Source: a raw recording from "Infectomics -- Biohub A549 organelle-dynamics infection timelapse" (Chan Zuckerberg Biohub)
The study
Live A549 human lung adenocarcinoma cells carrying a fluorescent organelle reporter are imaged in 3D over time on Mantis, a label-free and light-sheet fluorescence microscope. The archive covers uninfected, Zika-infected and dengue-infected cells, to follow organelles during infection.

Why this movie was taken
It is one of 12 dengue fields (MOI 5, wells B2 and C4) with this marker; 12 uninfected fields (B1, B4) are the control. It was not selected for its content. Top panel: fluorescence, green = TOMM20 (mitochondria), magenta = mCherry viral infection sensor. From general knowledge, not the record, such sensors are anchored in the endoplasmic reticulum and enter the nucleus once cut by the viral protease. Bottom panel: label-free phase of the same field, one plane. 33 frames, 28.3 min apart, 3.5 to 18.58 h after infection (taking the archive's 'hours post perturbation' as the first frame); 0.178 µm per pixel. Fluorescence is a projection that may not span the cells' full depth, shown with gamma 0.7 and fixed contrast; the brightest parts can saturate. Bleaching, drift and focus are uncorrected. Fields of one well may overlap, so they are not independent replicates.

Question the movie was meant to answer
Do the sensor's location and brightness, the mitochondria or cell shape change over these hours after dengue virus is added, and if so when and in which cells?

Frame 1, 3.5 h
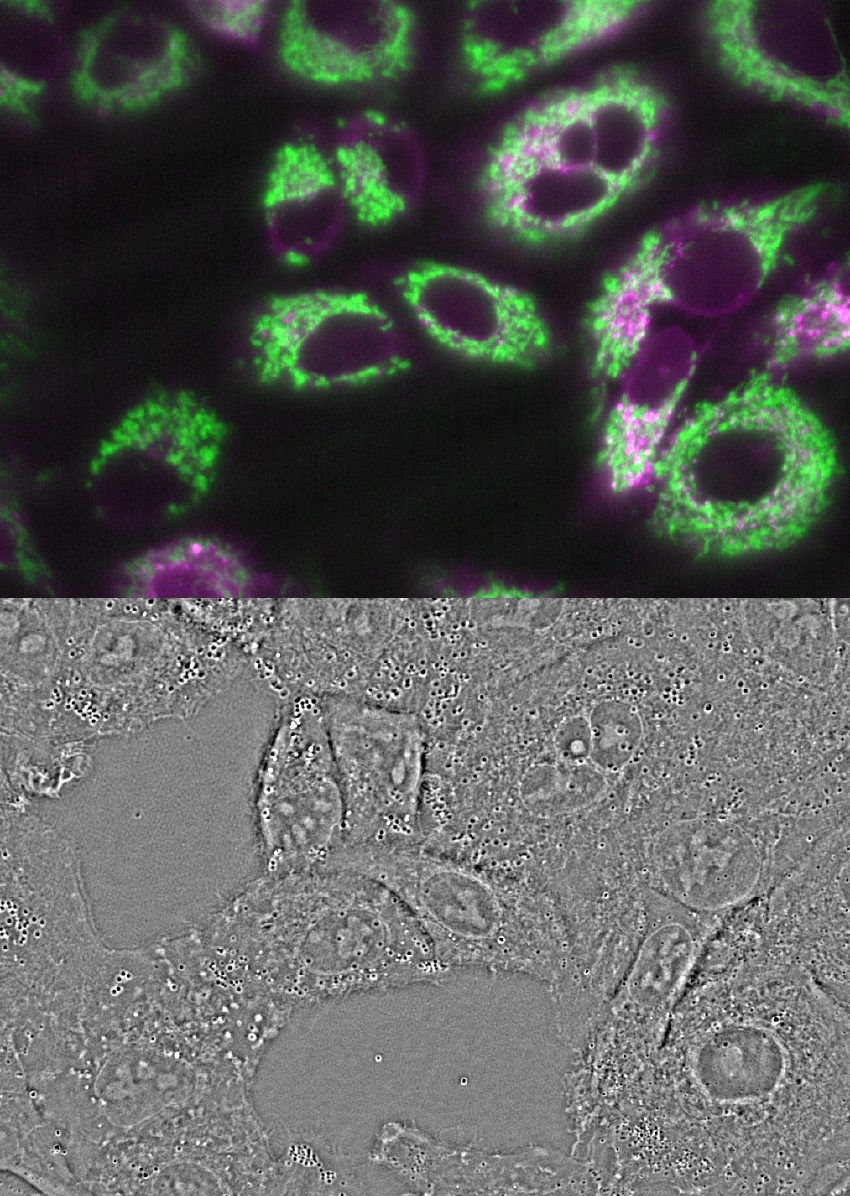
These A549 lung epithelial cells carry two reporters. TOMM20, a receptor of the import machinery on the mitochondrial outer membrane, outlines the mitochondria. The mCherry sensor should sit on the ER until dengue protease, NS2B-NS3, cuts it free to enter the nucleus. Dengue enters by endocytosis and its RNA is translated and copied on ER membranes, so a nuclear signal would report viral protein production rather than entry. In other dengue studies mitochondria have been reported both to elongate and to fragment, so either direction is possible here.

At 3.5 h no cell shows clear nuclear accumulation of sensor. In most cells the nucleus is darker than the cytoplasm, while sensor marks some nuclear rims, as expected for ER continuous with the nuclear envelope. Bright perinuclear puncta are probably sensor in lysosomes or aggregates. The narrow cell on the right has a faint, even nuclear haze, possibly baseline leak or out-of-focus ER; it is a reference to follow, not evidence of infection. Sensor level already varies between cells.

Mitochondria form dense perinuclear networks of short rods and threads, ringing some nuclei and lying to one side of others. The cells are spread in an incomplete sheet with distinct nucleoli and many refractile granules, probably lipid droplets. One cell has three nuclear profiles, a pre-existing abnormality common in tumour lines.

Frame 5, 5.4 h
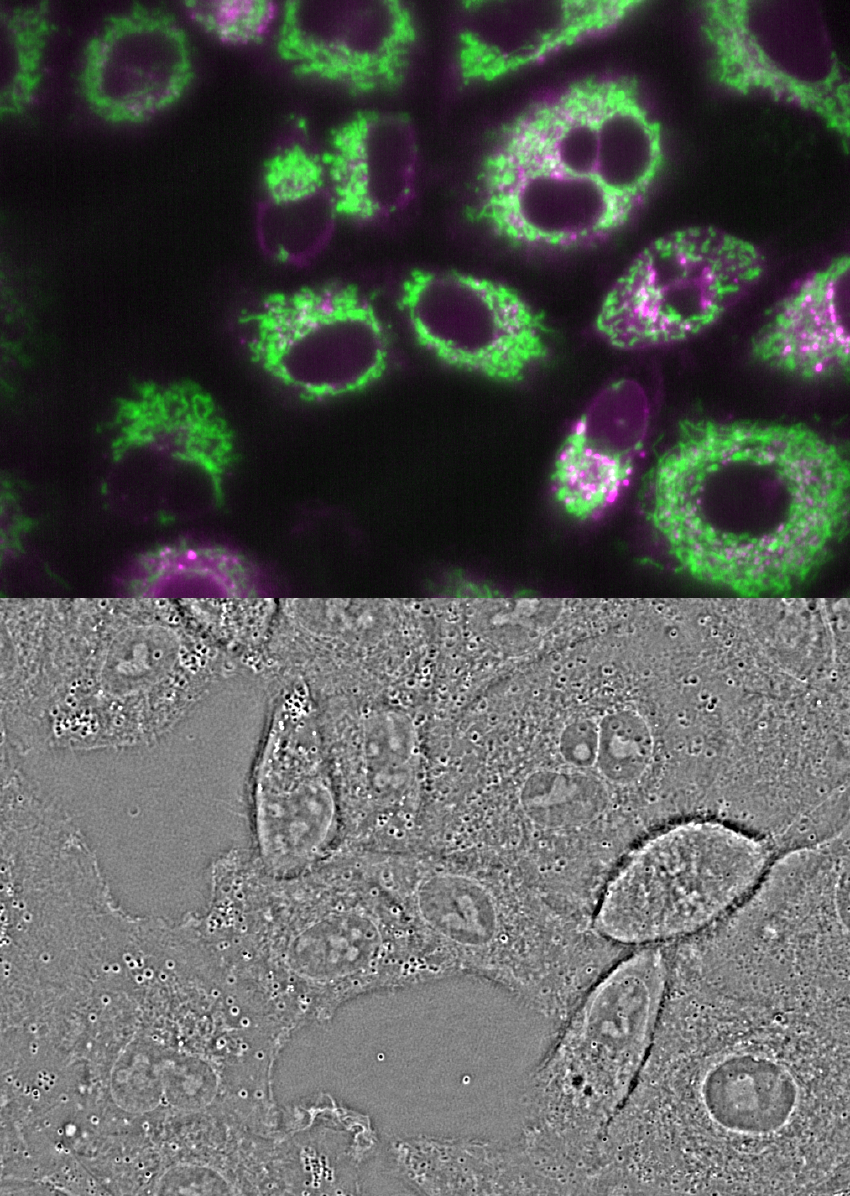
The large-nucleus cell on the right is most likely entering mitosis. By 4.9 h it had drawn its mitochondria in around a rounded nucleus. At 5.4 h it has pulled in to a thick, refractile lens, its nuclear outline and nucleoli are gone, and short, separate mitochondria fill the cytoplasm around a small, irregular clear zone, probably the condensed chromosomes. In other cells CDK1 activates the fission protein DRP1 at this stage, so that mitochondria can be shared between daughters. This fragmentation therefore fits division better than infection; early cell death could also round the cell, so whether it divides will decide.

Its narrow neighbour shifts and packs mitochondria and sensor puncta to one side of the nucleus. Its nuclear sensor haze persists without a clear rise, which favours baseline signal. Other nuclei remain darker than their cytoplasm and their mitochondria keep much the same networks. No cell yet reports protease activity, plausibly because too little NS2B-NS3 has accumulated, or the cell is uninfected.

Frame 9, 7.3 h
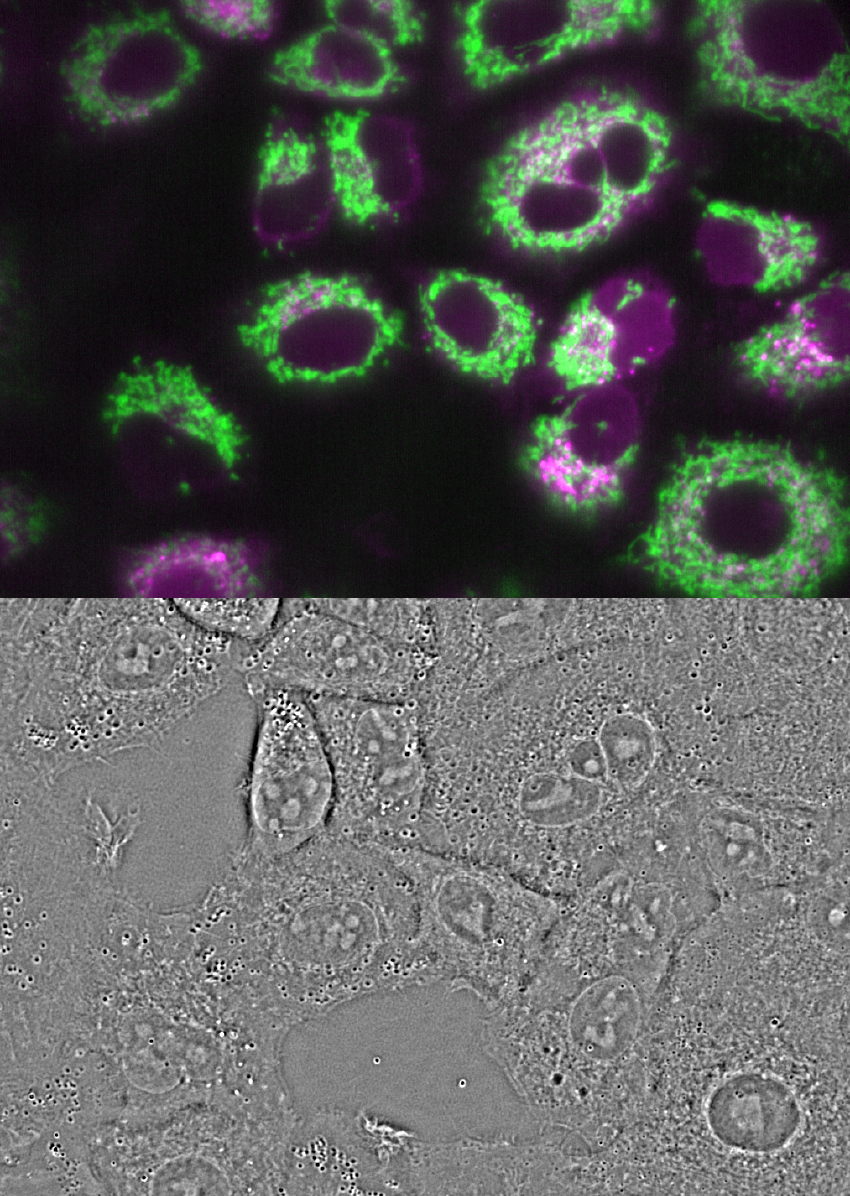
The rounded cell completed division, confirming that its mitochondrial fragmentation was mitotic. It had become two round daughters by 5.9 h, each with a share of TOMM20-marked mitochondria and sensor puncta. By 6.3 h both had re-spread and re-formed nuclei, and their mitochondria now form dense networks to one side, probably as fission subsides. One daughter's nucleus is lobed, possibly from imperfect segregation. A cell at the top edge rounds at 6.3 h and appears to divide too, so cells still cycle after dengue was added.

Both sisters now carry even nuclear sensor. The lobed nucleus holds about twice the mother's nuclear level, its sister's only slightly more than hers. Nuclear re-formation alone is a poor explanation: in uninfected cells of this dataset, four divisions give daughters whose nuclei stay darker than their cytoplasm, as expected while uncut sensor stays in membranes. The sisters therefore probably collect fragment that is already free, plausibly cut by a little early NS2B-NS3, although a thick, freshly divided cell can also look brighter. In another dengue reporter of this design, nuclear entry begins at about 8 h (PMC9640912). The narrow neighbour flattens, with its nuclear haze still not rising. Other undivided cells keep largely dark nuclei and similar mitochondria.

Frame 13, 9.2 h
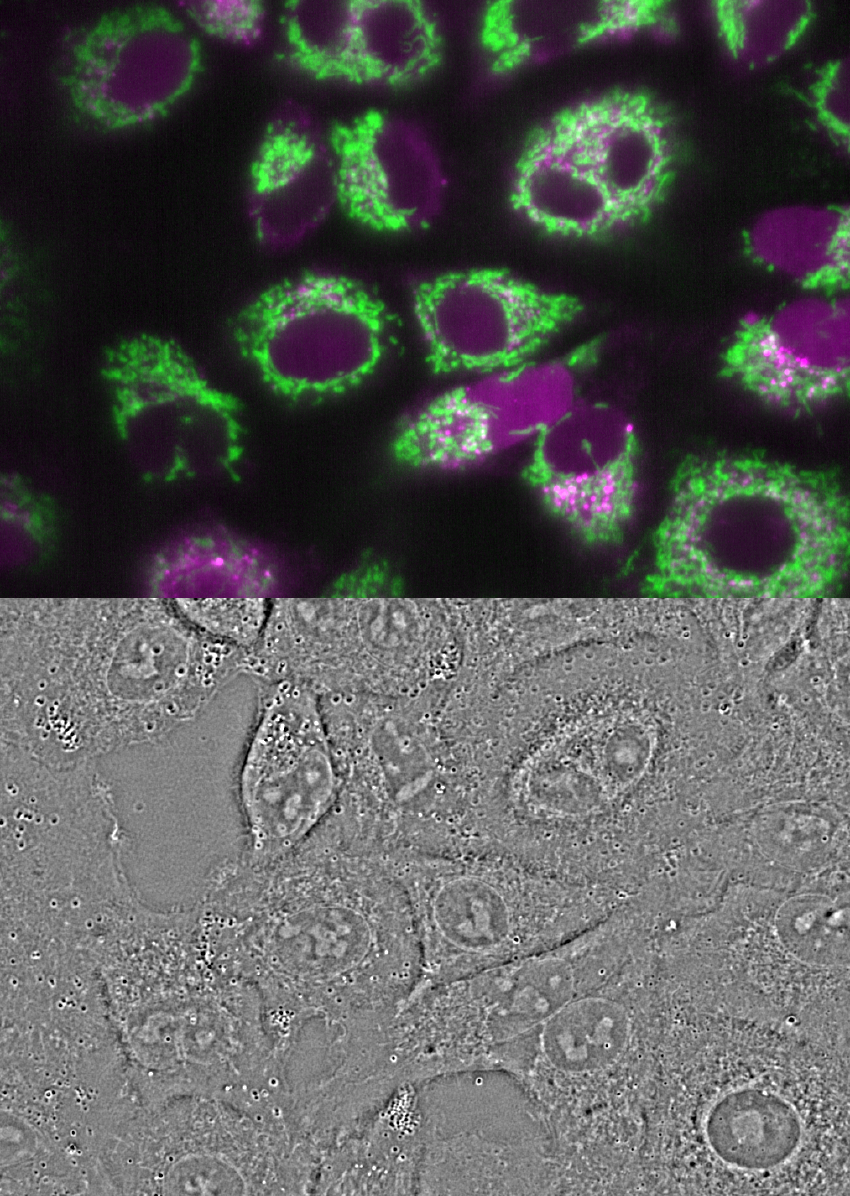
Freed sensor is beginning to collect in nuclei of undivided cells as well as recent daughters. The sister with the lobed nucleus polarises and squeezes between its neighbours, packing most mitochondria on one side of the nucleus and leaving a few threads along its flank. Its nuclear sensor rises by about 40% between 7.3 and 9.2 h and is now the strongest in the field, and its sister's rises similarly. The two oval cells beside it do the same without dividing: their nuclei gain about 40-55% while the diffuse sensor around them falls slightly. A rise in expression or thickness should brighten both compartments, so release from the ER and import fits better, and nuclei in uninfected fields do not rise over these hours. The large ring-shaped cell stays dark.

The large cell at the upper right rounds at 7.7 h and splits by 8.2 h. Its visible daughter's nucleus holds more sensor than the mother's did, again unlike uninfected divisions.

The multinucleate cell draws its mitochondria tighter around its nuclei and thickens there, possibly early rounding. Its smallest nuclear profile slips from view between 8.2 and 9.2 h, probably beneath mitochondria or another nucleus. Elsewhere mitochondria remain networked, without general fragmentation.

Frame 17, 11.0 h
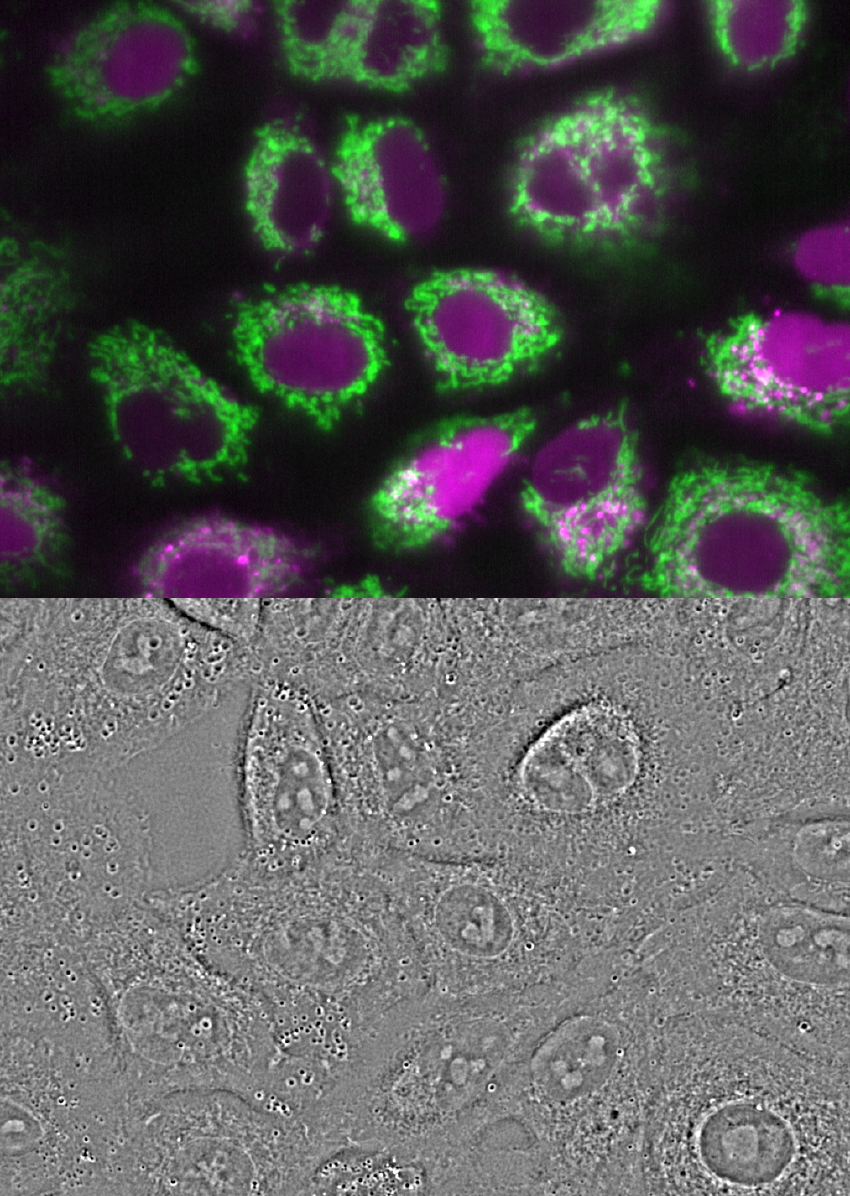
Sensor is now moving from ER to nucleus across most of the field. The polarised mitotic sister is furthest on: its nuclear sensor doubles between 9.2 and 11.0 h and outshines most of its cytoplasm, more than four hours after its nucleus re-formed, so leftover mixing from mitosis is unlikely. Its undivided neighbours rise by a similar proportion from a lower level, about 1.5- to 1.8-fold in the two oval cells and the multinucleate cell, without dividing. The large ring-shaped cell is still dim, but its nucleus has more than doubled and now about matches its cytoplasm. Diffuse sensor around the oval nuclei falls as the nuclei gain, which expression or focus would not explain, and nuclei in uninfected fields stay dark at this time. Cleavage by NS2B-NS3 is therefore the likeliest cause. The narrow puncta-rich cell and the left cell of the upper pair lag, which could reflect viral dose or replication timing.

Mitochondria stay networked even around the brightest nucleus, with threads crossing over or under it, so sensor entry precedes any obvious fragmentation.

The multinucleate cell thickens around its nuclei but keeps their outlines, so it has not visibly entered mitosis; contraction or early stress is possible. Neighbouring cells spread and nearly close the lower gap.

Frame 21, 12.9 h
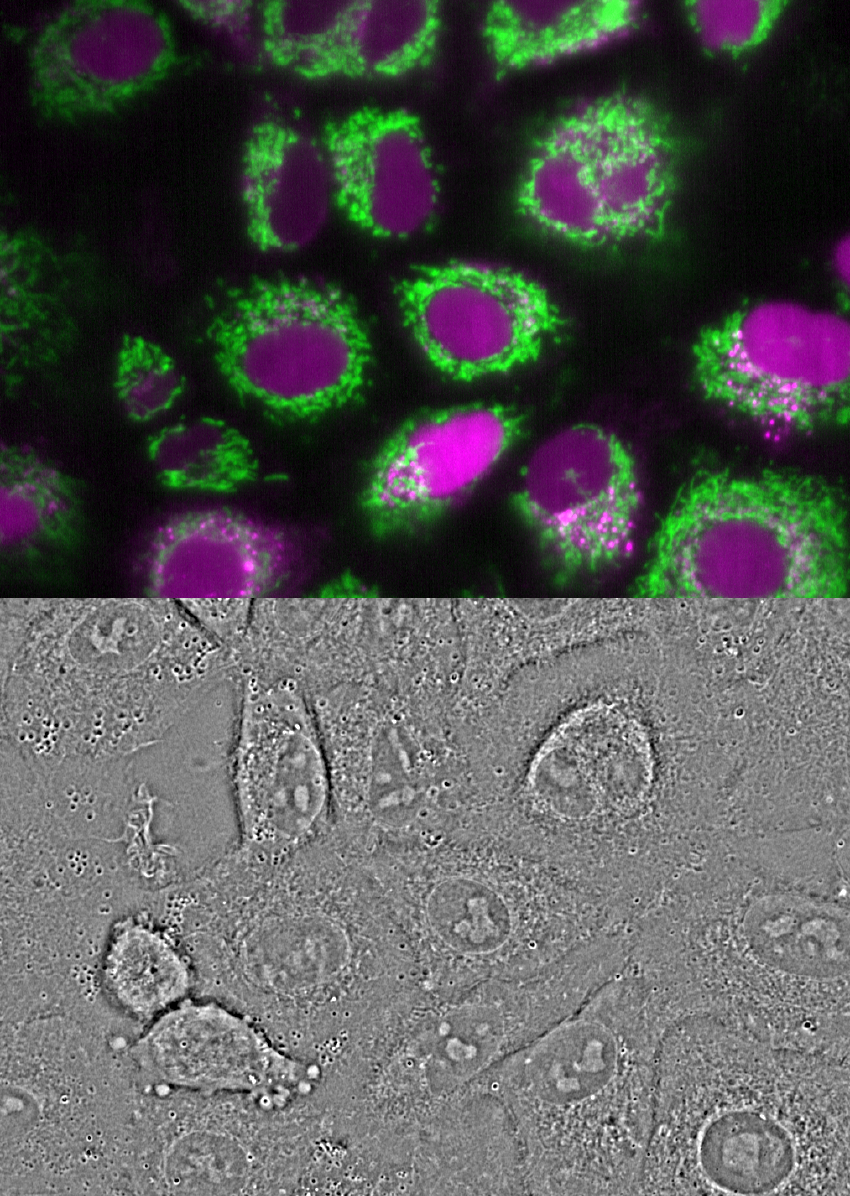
The undivided cell at lower left goes through mitosis and carries its freed sensor into both daughters. It makes little sensor, but by 11.0 h its nucleus was already brighter than its cytoplasm. It narrows by 12.0 h and is round with short, separate mitochondria by 12.5 h, when envelope breakdown lets the sensor spread through the cell. By 12.9 h it is two blebbing daughters, each with a share of TOMM20-marked mitochondria, and their new nuclei already hold several times more sensor than their cytoplasm. In uninfected divisions new nuclei stay darker than the cytoplasm, so this dim lineage probably has cut sensor too and simply expresses little. Blebbing is common as daughters leave mitosis, so it is not by itself a sign of viral death.

Undivided cells keep shifting sensor from ER to nucleus. In the multinucleate and large ring-shaped cells nuclear sensor roughly doubles between 11.0 and 12.9 h and now exceeds the cytoplasm around it, while the perinuclear haze thins. That loss argues against rising expression, and at MOI 5 near-universal infection is expected. The polarised sister stays brightest in the middle of the field, although near saturation could hide a further rise. Non-dividing cells, even the brightest, still show networked mitochondria.

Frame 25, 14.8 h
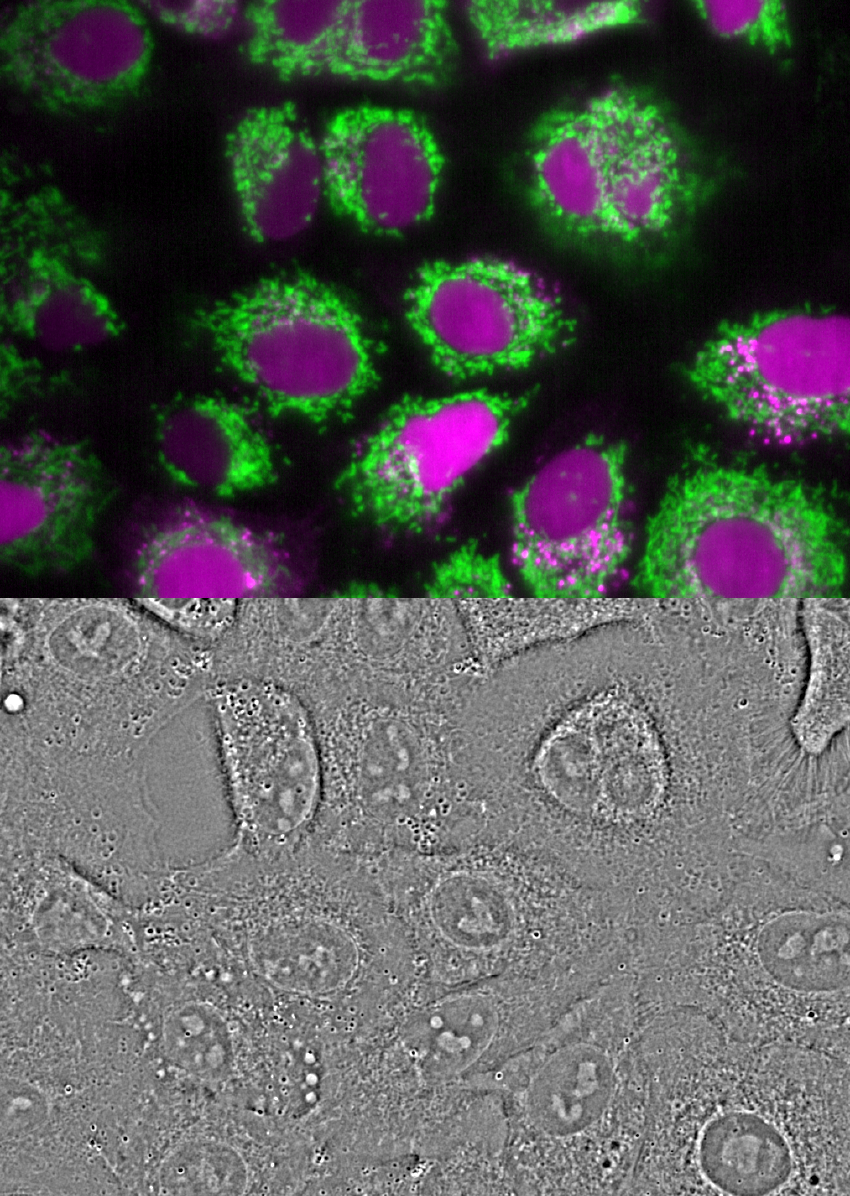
The dividing pair at lower left completes mitotic exit, so the earlier blebbing was not the start of death. By 13.4 h both daughters have dim nuclei with mitochondria gathering beside them. One flattens and shows nucleoli by 13.9 h, while the other crawls away with a trailing tail, then spreads.

About two hours after division, both nuclei are dim only in absolute terms. Each still holds roughly four to six times more sensor than its very faint cytoplasm, the reverse of uninfected cells. Low sensor expression therefore explains their dimness better than absence of viral protease, and brightness alone would misclassify this lineage.

Nuclear sensor keeps rising in undivided cells, by about 30-50% since 12.9 h in the multinucleate cell, the puncta-rich cell beside the polarised sister and the left cell of the upper pair, the latest to switch. The haze outside these nuclei is now well below the nuclear level and thinner than before, which fits continued cleavage and import rather than drift. The polarised sister is too near saturation to show more, and its mitochondria remain threads and short rods. The multinucleate cell stays thick without entering mitosis.

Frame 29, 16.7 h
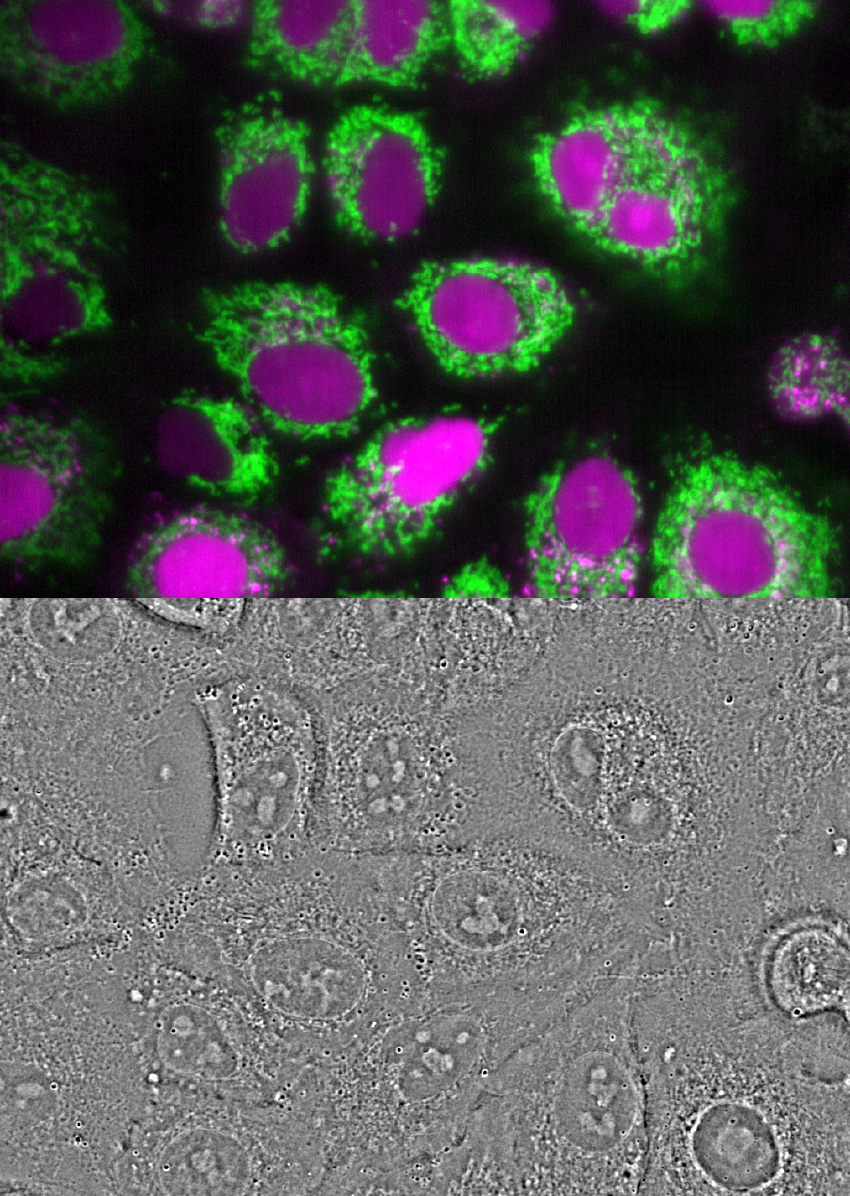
The cell at the right edge, which had one of the brighter nuclei, rounds up abruptly, most likely to divide. Its nucleus holds strong sensor until 16.2 h. By 16.7 h the visible part is a refractile ball of short mitochondria and sensor puncta, with no sensor-filled nucleus. Nuclear envelope breakdown would release the freed fragment and dilute it through the cytoplasm, whereas early death could also round the cell. The field edge cuts it off, so re-spreading or blebbing must decide. A cell at the top edge has just passed through this sequence: it rounds at 15.3 h, and by 15.8-16.7 h two neighbouring bodies there have sensor-filled nuclei, probably its daughters.

The multinucleate cell does the opposite: it flattens steadily, and its mitochondria spread out and uncover a second nucleus, while a third, fainter profile reappears beside the first. Its earlier thickening was therefore reversible contraction, not rounding for mitosis or progressive stress. Sensor also rises in the main nucleus that was never covered, so continued import is likely and uncovering explains only part of the gain in the other, which has a brighter spot over its nucleolus. The large ring-shaped cell gains about 40% too.

The low-sensor daughters remain dim, and the polarised sister stays near saturation. Mitochondria in the spread cells remain networked, so sensor entry still comes without general fragmentation.

